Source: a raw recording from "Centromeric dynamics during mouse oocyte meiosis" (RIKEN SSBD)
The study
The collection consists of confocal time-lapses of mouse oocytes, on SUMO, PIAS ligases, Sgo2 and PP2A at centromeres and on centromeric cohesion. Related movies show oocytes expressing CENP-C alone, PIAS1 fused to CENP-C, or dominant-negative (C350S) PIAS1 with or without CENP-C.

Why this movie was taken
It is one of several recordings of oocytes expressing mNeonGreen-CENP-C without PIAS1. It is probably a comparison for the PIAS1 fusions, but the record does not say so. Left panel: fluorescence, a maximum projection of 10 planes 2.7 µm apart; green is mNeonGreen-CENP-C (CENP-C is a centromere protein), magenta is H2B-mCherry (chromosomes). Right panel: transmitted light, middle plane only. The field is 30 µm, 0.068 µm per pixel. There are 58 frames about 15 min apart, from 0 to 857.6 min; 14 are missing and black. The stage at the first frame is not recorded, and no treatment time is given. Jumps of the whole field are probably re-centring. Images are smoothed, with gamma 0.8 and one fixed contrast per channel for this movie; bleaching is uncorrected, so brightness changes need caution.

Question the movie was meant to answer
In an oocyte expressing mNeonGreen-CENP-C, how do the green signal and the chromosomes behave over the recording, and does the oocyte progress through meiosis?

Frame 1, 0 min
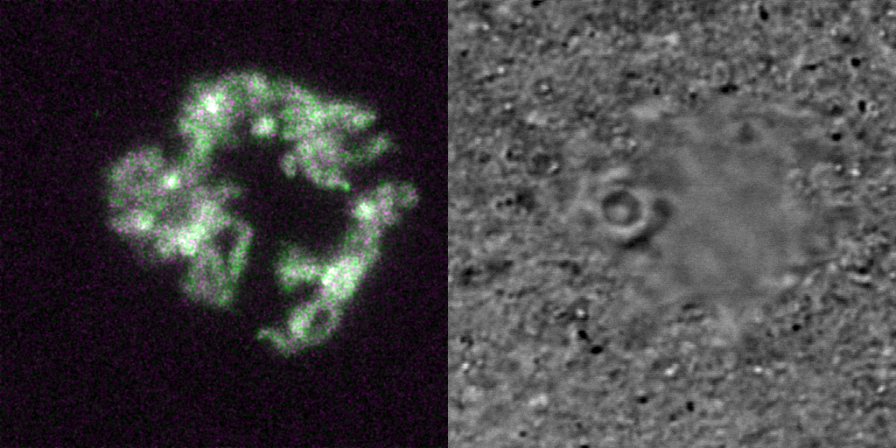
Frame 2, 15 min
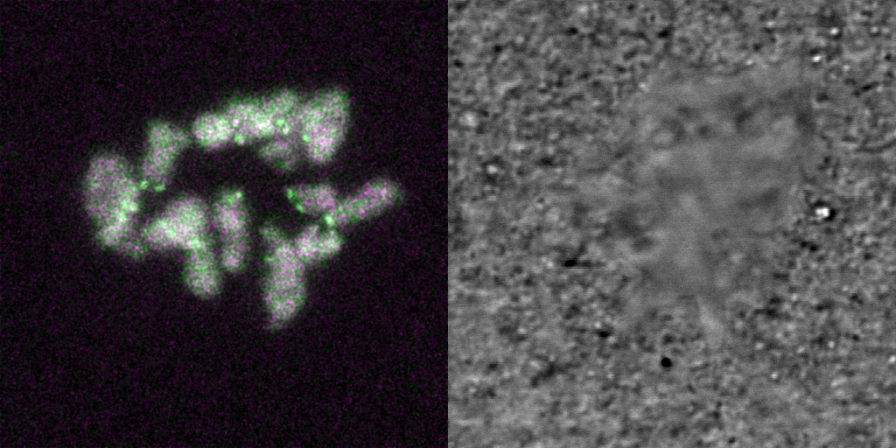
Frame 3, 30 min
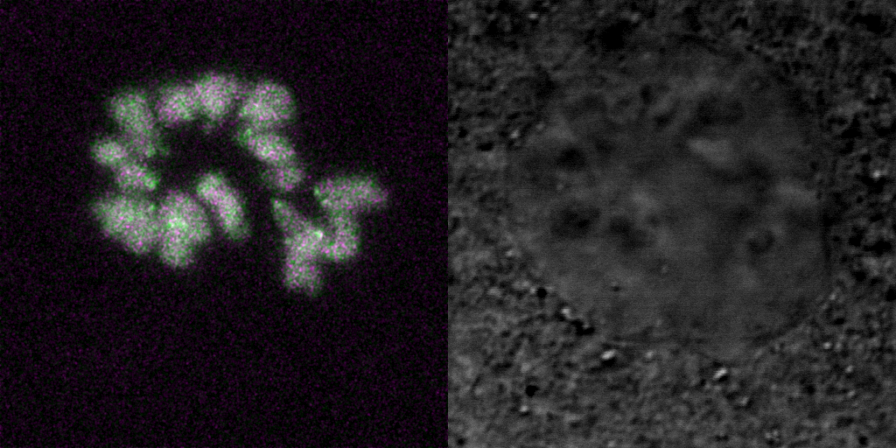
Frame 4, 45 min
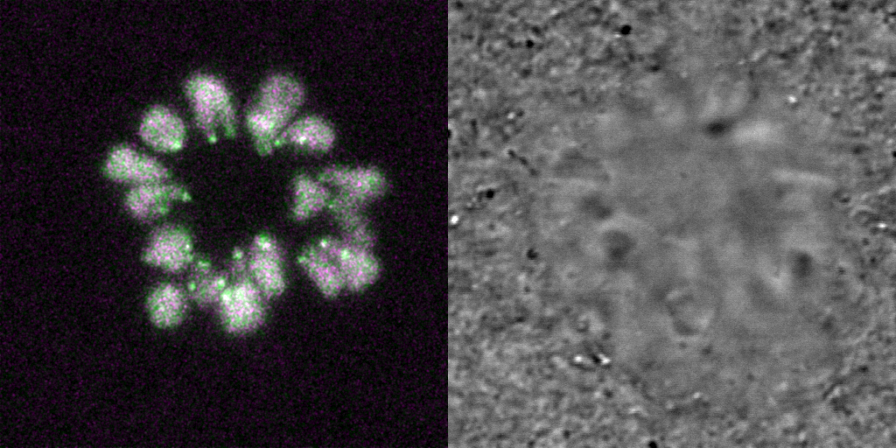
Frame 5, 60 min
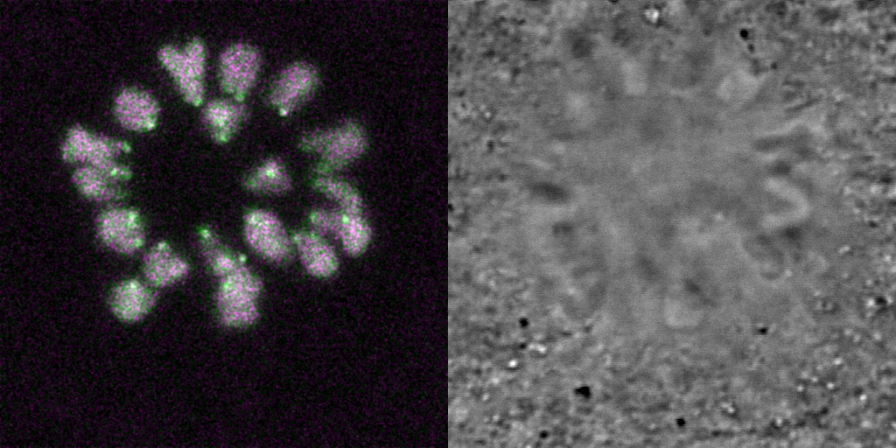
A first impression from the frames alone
CENP-C coats whole chromosomes twice, in early prometaphase I and again around telophase I, and leaves each time. CENP-C is normally restricted to CENP-A chromatin. Here it coats whole chromosomes at 0-60 min, is nearly absent from the arms by about 200-346 min, coats the retained chromatin strongly at 376-406 min, and is low on the arms again at 451-481 min. The return is too strong for compaction alone, because the CENP-C to H2B ratio also rises. The two coated windows sit on opposite sides of the CDK1 peak, and the notes say sibling nuclei before breakdown hold CENP-C mainly in dots. Low CDK1 alone therefore explains it poorly. A phosphatase-dominated state, or chromatin newly exposed to a cytoplasmic pool of excess protein, may fit better. Overexpression is the simplest cause of the coating, but the cell-cycle gating is not explained by it.

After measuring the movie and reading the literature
Tagged CENP-C coats whole chromosomes twice
In all four mouse eggs examined that made extra tagged CENP-C, the protein spread over entire chromosomes around the time the nucleus opened, largely retreated to the centromeres, and briefly spread over them again as the first division ended; the cause is untested.

The cause is untested: these movies contain no inhibitor, kinase reporter, tag-only control, dose series or endogenous staining. What is seen is a repeatable pattern of an exogenous protein.

CENP-C normally marks centromeres. In 4 of 4 oocytes expressing mNeonGreen-CENP-C, it also covers whole chromosomes at two stages. In L19 the recording begins around nuclear breakdown with green all over the chromosomes. The green-to-H2B ratio falls slowly from 1.29 to 0.30 by 346 min while centromere dots stay clear. After anaphase I it is 0.85-0.94 at 376-406 min, and by 481 min it is 0.24. Anaphase falls between about 350 and 620 min across oocytes, and the return follows it.

Projection and packing do not make the return. At equal H2B brightness green rises 2.5- to 7-fold in the four oocytes, the dimmest fifth of arm pixels rises too, and dot contrast is nearly flat. They do inflate it: in L18 the ratio drifts from 0.19 to 0.29 with chromosome shape alone. The one PIAS1(dn)-CENP-C oocyte returns weakly, 1.6- to 2.2-fold at matched brightness, so it is the least secure case. Onset of the first coat is also partly optical, since H2B triples at breakdown in L21, and arms in intact nuclei are not empty. PIAS1(dn) without CENP-C, one movie, shows no clear coat.

The first reader argued that low CDK1 explains this poorly. That argument is weak. CDK1 activity is reported to rise gradually through meiosis I (PMC6416240), and cyclin B1 to reach its minimum about 10 min after anaphase starts (PMC6168559). A slow decay and a late-anaphase return fit an M-phase-kinase-suppressed chromatin affinity; in three oocytes with a usable frame, homologues are apart before the coat is strong. Against it, the intact nucleus also has low CDK1 yet less arm signal, so protein access must matter too. Exposure at breakdown can help the first coat but not the second. CDK1, other kinases and phosphatases cannot be separated. Polar-body chromatin looks more coated than the oocyte's set in two oocytes, but it is also denser, so I draw nothing from it.

The likely source, Ding et al. 2018, could not be read. The nearest opened paper, PMC13679647, uses the same fusion in mouse oocytes and reports kinetochore localization, with no arm coat in the passages read. What remains as new is the two-phase coat itself, probably dose-dependent. Phosphorylation-gated chromatin binding is familiar (BAF), so this is a new case of a known kind. Next tests: tag-only control, endogenous staining at late anaphase, CDK1 inhibition at metaphase I and a dose series.

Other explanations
Probabilities are judgements.

1. Chromatin newly exposed to a cytoplasmic pool: likely contributes to the first coat (about 60% as a contributor; L26 goes from 0 to 1.36 within 45 min). About 5% as sole cause of both, since metaphase chromatin is already exposed.

2. Phosphatase-dominated exit state distinct from CDK1 decline (the reader's preference): about 20%. Not separable here.

3. Post-anaphase SUMO wave: about 8%. L26 has the weakest return relative to its first coat (0.26, against 0.54-0.73 in the three same-day CENP-C oocytes and about 2 in L7). n = 1, different fusion and dose; it does not obviously explain the first coat.

4. Compaction, projection, focus, gain or display as the main cause of the return: below 3% for the four CENP-C oocytes. They do inflate the ratio, up to about 1.5x (L18), so in L26 they may account for much of the rise.

5. mNeonGreen itself binding chromatin: about 3%. L11 shows no clear coat, but it is not a tag-only control.

6. CENP-A or nucleosome remodelling on arms: about 3%. Fast onset and loss argue against it (inference).

Something else: about 8%. Overexpression is assumed to set the extent of the coat; dose was not tested.

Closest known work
- PMC13679647 (opened): nearest. Same: mNeonGreen-CENP-C mRNA in mouse oocytes, videos from GVBD to metaphase II, with an mNeonGreen-alone control. Differs: the passages read report kinetochore localization and none mentions an arm coat or telophase return. Videos 7 and 8 would be a direct test but could not be viewed. Left as new: the two-phase arm coat in 4 of 4 oocytes.

- PMC10721191 (opened). Same: transgenic CENP-C in oocytes. Differs: Drosophila; ectopic CENP-C follows overexpressed CID, with no two stage-specific coats.

- PMC4236741 (opened). Same: CENP-C ectopic on chromosomes when CENP-A is overexpressed. Differs: CENP-A-dependent, no cell-cycle gating.

- PMC6416240 and PMC6168559 (opened). CDK1/cyclin B1 timing in mouse MI; no CENP-C coat in the passages read.

- PMC7438335 (abstract only). BAF is released from chromatin by mitotic phosphorylation and restored by PP2A at exit. Same logic, different protein and organism.

- Ding et al. 2018 (not readable).

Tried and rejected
- Compaction (matched-H2B pixels, dense late chromatin, three exponents): does not remove the return in 4 of 4 CENP-C oocytes; leaves only 1.6-2.2x in L26.
- Crowded dots under maximum projection: the dimmest fifth of arm pixels rises too.
- Focus or gain: dot contrast nearly flat while arms rise.
- Bleaching as the cause of the decline: arms fall faster than dots, then recover.
- Tag or bleed-through: L11 has no clear coat, only small ratio excursions around zero, including a dip to about -0.1 near 500 min.
- Polar body keeping the coat longer: withdrawn as support, because density could explain it.
- Depletion of the cytoplasmic pool during the return: no clear drop, and signal is too near background to tell.
- Absolute ratios between movies: not compared, because contrast is set per movie.
- PIAS1 effect on the return: one oocyte, a lead only.

